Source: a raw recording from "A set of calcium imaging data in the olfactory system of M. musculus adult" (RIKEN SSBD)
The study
Two-photon GCaMP imaging of the adult mouse olfactory system, comparing activity during nasal airflow and during odors at several dilutions. This is one recording of many, not chosen for what it shows.

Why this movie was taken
It is the blank trial (no odor, inferred from the file name) of a concentration series; related trials used octylamine or 'Pna' (probably phenethylamine). The living mouse is tracheotomized, with artificial sniffing, one cycle per 0.6 s (inferred). GCaMP3 reports calcium in mitral/tufted cells (probably their dendrites in glomeruli, inferred). Both panels show the same 509 x 24 µm strip. Top: gray fluorescence, lightly smoothed. Bottom: dF/F against the mean of 37-42 s, blurred 4 µm: black no change, red +30%, yellow +80%, white +150% or more, blue -25%, cyan -50%. 377 frames, 0.106 s apart, each the mean of 3 scans, cover 37.0-76.9 s of a 77 s recording. Any stimulus or valve times are unknown; there is no breathing trace. No motion or bleaching correction, so movement, focus drift or bleaching can also change the colors.

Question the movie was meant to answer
Without odor, does mitral/tufted cell fluorescence change during artificial sniffing, and if so where and when?

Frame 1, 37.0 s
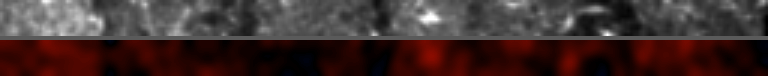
Mitral and tufted cells, the output neurons of the olfactory bulb, probably fill this strip with their dendritic tufts, each tuft sampling one glomerulus where sensory axons sharing a receptor converge. Glutamate from those axons depolarizes the tufts, calcium enters, and GCaMP3 brightens, while periglomerular and other interneurons restrain the response. In other work, rhythmic air movement without odor drives olfactory sensory neurons, at least partly by mechanosensation, and mitral/tufted cells lock to it (PMC7378796). This blank trial asks whether artificial sniffs, one per 0.6 s or about six frames, do so here; GCaMP3's slow kinetics would blunt such a rhythm without abolishing it.

The neuropil now lies in mottled patches of differing resting fluorescence, brightest at one end of the strip and in a compact spot near the middle. The dark gaps between them are probably glomerular borders, unlabelled cell bodies or vessels. Most patches average 4–10% above their own 37–42 s mean, approaching +20% only at the center of the compact spot, and the patch between the two main dark gaps just 2%. The tufts may be on the crest of a sniff-locked or spontaneous calcium rise, but one frame cannot separate that from early bleaching or a focus shift. With this frame inside the baseline window, the mean is not necessarily a silent state.

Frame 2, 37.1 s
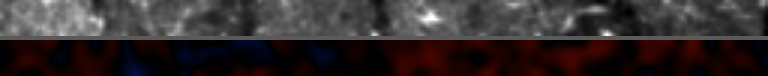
The tufts are probably beginning to clear calcium from the raised state of the first frame. In 0.1 s the brightest neuropil falls from about 9% to 2% above its mean and the patch across its dark border from 5% to zero, while the half with the compact spot stays 3–6% up and the spot itself loses about half its elevation. In cortical dendrites in slices, GCaMP3 loses half its signal about 190 ms after a short spike train (PMC3465963), so a partial fall of this size within one frame is possible for calcium.

Because the drop crosses many patches at once and the resting pattern holds its place, a small axial shift of the brain with heartbeat or breathing, or frame-to-frame noise, would look similar over a single step; bleaching is too slow to explain it. A sniff-locked response would have to recur about every six frames in the same patches.

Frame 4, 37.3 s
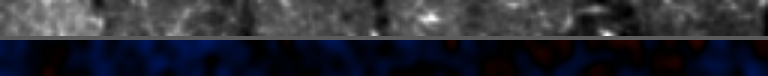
The tufts are probably in the falling phase of a weak calcium rise: the dimming runs for about 0.2–0.3 s rather than stopping after one frame, which is near half an artificial sniff cycle and compatible with GCaMP3's decay. The brightest neuropil reaches about 4% below its mean at 37.2 s and is already edging up, whereas the half with the compact spot arrives about a frame later, ending near or 2% below its mean as a weak mosaic of small rises and dips.

The lag could mean that glomeruli differ in timing, but a slight tilt of the brain through the focal plane would also dim one half first. The whole fall from the first frame is about 13% in the brightest neuropil and under 5% in the patch between the two dark gaps, so it is not uniform. The resting pattern holds its place, and movement remains possible. If sniffing drives the change, the same patches should brighten again within a few frames.

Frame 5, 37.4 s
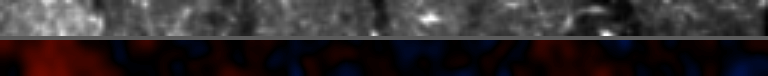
The tufts in the brightest neuropil are probably taking up calcium together, as a glomerulus would if its sensory axons had just released glutamate onto them. Within one frame this patch goes from about 2% below its mean to 8% above it, the largest jump in the strip. The neighboring neuropil across the dark border, probably a glomerular edge, climbs by about 6% but only returns to its mean, and the compact spot stays slightly below its own. GCaMP3 rises and decays on broadly similar scales in neurons, with half times near 0.2 s after a short spike train (PMC3465963), so this quick partial rise need not be followed by a long tail.

The different sizes on the two sides of the border favor local activity more than the earlier dip did. The texture inside the patch does not slide sideways, but a tilt or axial shift could still brighten one end first. Airflow-driven sensory input is a plausible cause, as is spontaneous firing. A sniff-driven rise should return about every six frames.

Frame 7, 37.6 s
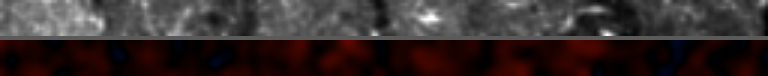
The tufts across the strip are probably going through a weak calcium rise that reaches the brightest neuropil first and the rest about a frame later. That neuropil holds +7% for one more frame, then drops to +3%, while the tissue through the middle and around the compact spot climbs to about 4–6% above its own mean and largely stays there. The jump at 37.4 s was therefore the leading part of a broader rise.

The brightest neuropil also led the earlier dip, and the broad elevation returns about 0.6 s after the first frame, near one artificial sniff. Airflow-driven input arriving at slightly different latencies in different glomeruli would do this, but so would a brain that tilts rhythmically with breathing or pulse. The fall over 0.1–0.2 s is only a few percent and partial, so GCaMP3's decay does not rule calcium out. One return cannot establish a sniff rhythm.

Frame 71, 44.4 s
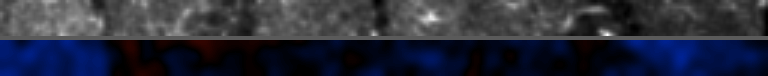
The mitral/tufted tufts have kept cycling through the roughly eleven sniffs since 37.6 s, once every 0.6 s, which makes airflow-driven input the leading explanation. The brightest neuropil swings by about 15–20% each time. In the latest cycle it goes from 11% below its mean to 4% above and back to 12% below, and the patch across its dark border crests near +9% about a frame later. Averaged over these cycles, the brightest neuropil leads that neighbor slightly, by about 20 ms, and leads the middle patch and compact spot by about 70 ms. Timing that differs between patches suits glomeruli with their own latencies, as in other work on clean-air sniffing (PMC7378796). Within the cycle the fine texture keeps its shape and sideways motion is only about 0.1 µm, though a small axial component cannot be excluded.

Slower changes ride on the rhythm and differ by patch. The patch across the first border crested near +13% at 39.9 s, sagged to about −10% by 41.6 s, then recovered from 42.2 s. The far end, beyond the dark ring-like structure, was near its mean and has slipped about 6% below it since about 42 s. The middle patch barely moved, so uniform bleaching is not the cause; shifting tonic input or inhibition, or local focus drift, could be.

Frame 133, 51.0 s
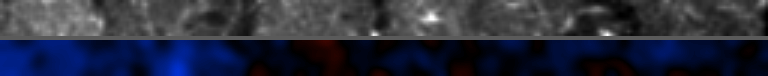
The tufts still cycle with the artificial sniff, but the tissue beneath that rhythm has changed patch by patch. The brightest neuropil climbs from about 14% below its mean to its mean, then falls within the 0.6 s cycle. The compact spot crests near +6% and the middle patch near +2%, the middle a frame or so last.

The patch across the first dark border, which reached +9% in the cycle at 44.2 s, now stays 6–11% below its mean throughout. It has wavered since 45 s, mostly low but touching +6% around 49 s before falling again. Weaker sensory drive or stronger local inhibition could quiet one glomerulus in this way. The outlines around its dark oval and its fine texture match those of the first seconds, so a focus shift large enough to redraw the tissue is not seen, although a subtle one could still alter brightness. The far end has recovered to between −4% and +3% for most of the cycle, so its earlier dimming was reversible and not bleaching. Such unlinked drifts at separate sites fit glomeruli whose tonic drive wanders independently better than one tilting brain; none is a sustained no-odor response.

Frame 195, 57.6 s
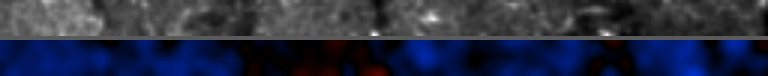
The mitral/tufted tufts keep their sniff rhythm, but patches changed level in opposite directions around 55 s. The brightest neuropil had sunk to troughs near −18% and crests near −5%; then two successive sniffs at 55.6 and 56.1 s crested at +10% and +7% before it sank again. The burst ended at the dark border: the neighboring patch fell meanwhile. From 55.2 s the compact spot and the neuropil beyond it sagged by about 5% and have stayed low. Odor responses in related trials begin at about 55.1–55.5 s, so these tufts may be reacting to a blank-valve switch, through a flow change, a trace odor or inhibition from another glomerulus; coincidence is possible.

The neuropil between the two dark gaps, about 80 µm across and so plausibly a single glomerulus, now stands apart. It cycles between about −1% and +5% while both neighbors stay below their means, with the change falling close to the gaps. Sharp borders and unaltered texture favor local activity without fully excluding movement.

The brightest neuropil still swings from about −16% to just above its mean. It appears to peak in the same frame as the middle patch here, but over many cycles the middle lags it by about 50–70 ms, less than one frame. The fall is only slightly slower than the rise.

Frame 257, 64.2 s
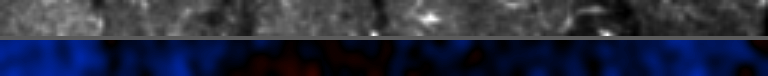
The mitral/tufted tufts keep their sniff rhythm, and the patches that sagged have recovered together. The compact spot and the neuropil beyond it stayed low until about 61 s, then within about two sniffs from 61.5 s returned to cycling around their means, cresting at about +4% at 64.0 s beside a middle patch at +5%. In related trials odor responses fall at about 61–62 s, so the sag spans the time when an odor would be delivered and fits a valve-linked dip in drive or rise in inhibition. The compact spot keeps its shape while regaining brightness, which gives no sign of a return to focus.

The far end rose abruptly at 57.9 s, held slightly above its mean for about 2.5 s with crests near +6%, then fell back below it. Its rise ended at the ring-like structure while other patches did not follow, so one or more glomeruli there probably received extra input; a trace of odor or spontaneous firing could supply it.

The brightest neuropil barely crested at 61.5 s, reaching −13% and then a trough near −23%, before resuming swings of about 15% with crests just below its mean. The tissue beside the dark oval also stays mostly low. Changes restricted to particular patches argue against uniform bleaching, and none is sustained.

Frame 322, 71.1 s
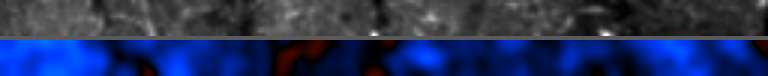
The mitral/tufted tufts have lost their sniff rhythm everywhere at once, and most have let calcium run down to a lower floor. Cycles of about 15% continued in the brightest neuropil until a last crest at 69.9 s. From there it dimmed smoothly over about 1 s to 31% below its mean, half of the fall taking 0.36 s. The patch across its border, the compact spot, the neuropil beyond it and the far end fell with it to about −15, −21, −10 and −20%, with half times of 0.2–0.4 s. That is a GCaMP3-like decay rather than an instant step, and its steepest part is no faster than the falls within ordinary cycles, so those falls were also slow enough to be calcium. Related trials lose the same rhythm at the same time, so the artificial sniffing probably stops here by protocol: airflow-driven glutamate release ends, and the tonic calcium that repeated sniffs had sustained drains away.

The patch between the dark gaps loses only about 4% and develops small local rises, so its tufts depend least on airflow. A thin process beside the brightest neuropil brightens while its surroundings dim, and fine texture changes in several patches. That could be individual dendrites rising or falling, or a slight focus shift as airflow stops; the sparing argues against uniform bleaching.

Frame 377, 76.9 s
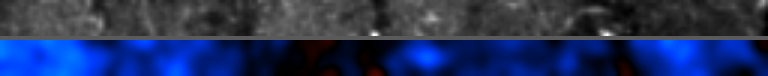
One glomerulus-sized patch has been active on its own while the rest of the strip stayed in the unsniffed state. The tufts between the two dark gaps climbed slowly from about 5% below their mean at 74 s to 8% above it at 76.1 s, with the strongest points near +20%, then dropped to baseline within about 0.3 s. The rise stopped close to both gaps and the neighbors stayed flat, so it was probably a spontaneous calcium event in one glomerulus's tufts; whole-strip movement would not pick out this patch, although a very local focus change could contribute.

Elsewhere the rhythm has not returned across about ten sniff periods. The brightest neuropil holds about 32% below its mean, the compact spot about 21–24% and much of the far end about 20%, with no detectable 0.6 s cycle in the tissue that swung before. This fits a lasting pause in sniffing, with the 37–42 s mean having included sniff-driven calcium and this floor lying closer to rest. The thin process has faded steadily since 71 s while its surroundings stayed low, which could be a decaying calcium rise in one dendrite or slow focus drift. Without odor, sniffing was accompanied by a persistent rhythm in most patches, and its end unmasked a lower resting level.

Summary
Mitral and tufted cells probably filled this strip with dendritic tufts, where glutamate from olfactory sensory axons raises calcium and brightens GCaMP3 while interneurons restrain the response. From 37 s to 69.9 s most patches cycled with a period of 0.600 s, the artificial sniff. Swings were about 15–20% in the brightest neuropil, around 10% near the compact spot and about 5% in the glomerulus-sized middle patch. The brightest neuropil led, its neighbor followed by about 20 ms, and the middle patch and compact spot by 50–70 ms. Slower changes differed by patch. The brightest neuropil's level declined, apart from a burst at 55.6–56.1 s; the compact spot and the neuropil beyond it sagged from 55.2 to 61.5 s; and the far end rose from 57.9 to about 60.3 s. After the last crest at 69.9 s the rhythm stopped everywhere and most patches dimmed over about 1 s, the brightest neuropil to 32% below its mean with a half time near 0.36 s. The middle patch lost little and later rose alone to +8% at 76.1 s.

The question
Yes. Without odor, fluorescence changes with each sniff in nearly all the neuropil, most in the brightest patch and least in the middle one, and a raised tonic level accompanies the sniffing. Both end together at about 70 s here and in three related odor trials. Calcium is the best explanation. The fall after the stop follows a GCaMP3-like decay, and falls within the cycles fit the same rate. Timing differs between patches, fine texture stays put within the cycle, and sideways motion is about 0.1 µm. In the octylamine 1:300 trial the rhythm nearly vanishes around the compact spot during odor while the brightest neuropil keeps cycling, and the spot takes on its dim unsniffed form even though sniffing continues; movement locked to the sniff could not easily be switched off in that way. Mechanosensory input from airflow is the likely drive, as in other work (PMC7378796), but trace odor in the air is not excluded, there is no airflow record, and a small axial component may add to the signal.

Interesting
1. Sniffing appears to hold tonic calcium up: when it stops, fluorescence sinks below even the earlier troughs in all the strongly cycling patches. I am confident of the fall and fairly confident that it is calcium. A calcium-independent red fluorophore and repeated sniff pauses, before and after blocking sensory input, would test it.

2. The sag of the compact spot and the neuropil beyond it (55.2–61.5 s) matches the time of odor responses in related trials (about 55.1–62 s), and the far end, which responds strongly to octylamine, rises weakly inside it. A blank-valve flow change or trace odor with lateral inhibition could explain both. Confidence is moderate for the timing and low for the cause. Repeated blanks with recorded valve and flow traces would decide.

3. The middle patch cycles least, loses least when sniffing ends, then rises alone at 75–76.3 s. Related trials show that it responds strongly to 'Pna', so its tufts work; its sensory neurons may simply be less sensitive to airflow, and the late rise may be spontaneous. Confidence is moderate. Graded airflow without odor, with volumetric imaging, would test it.

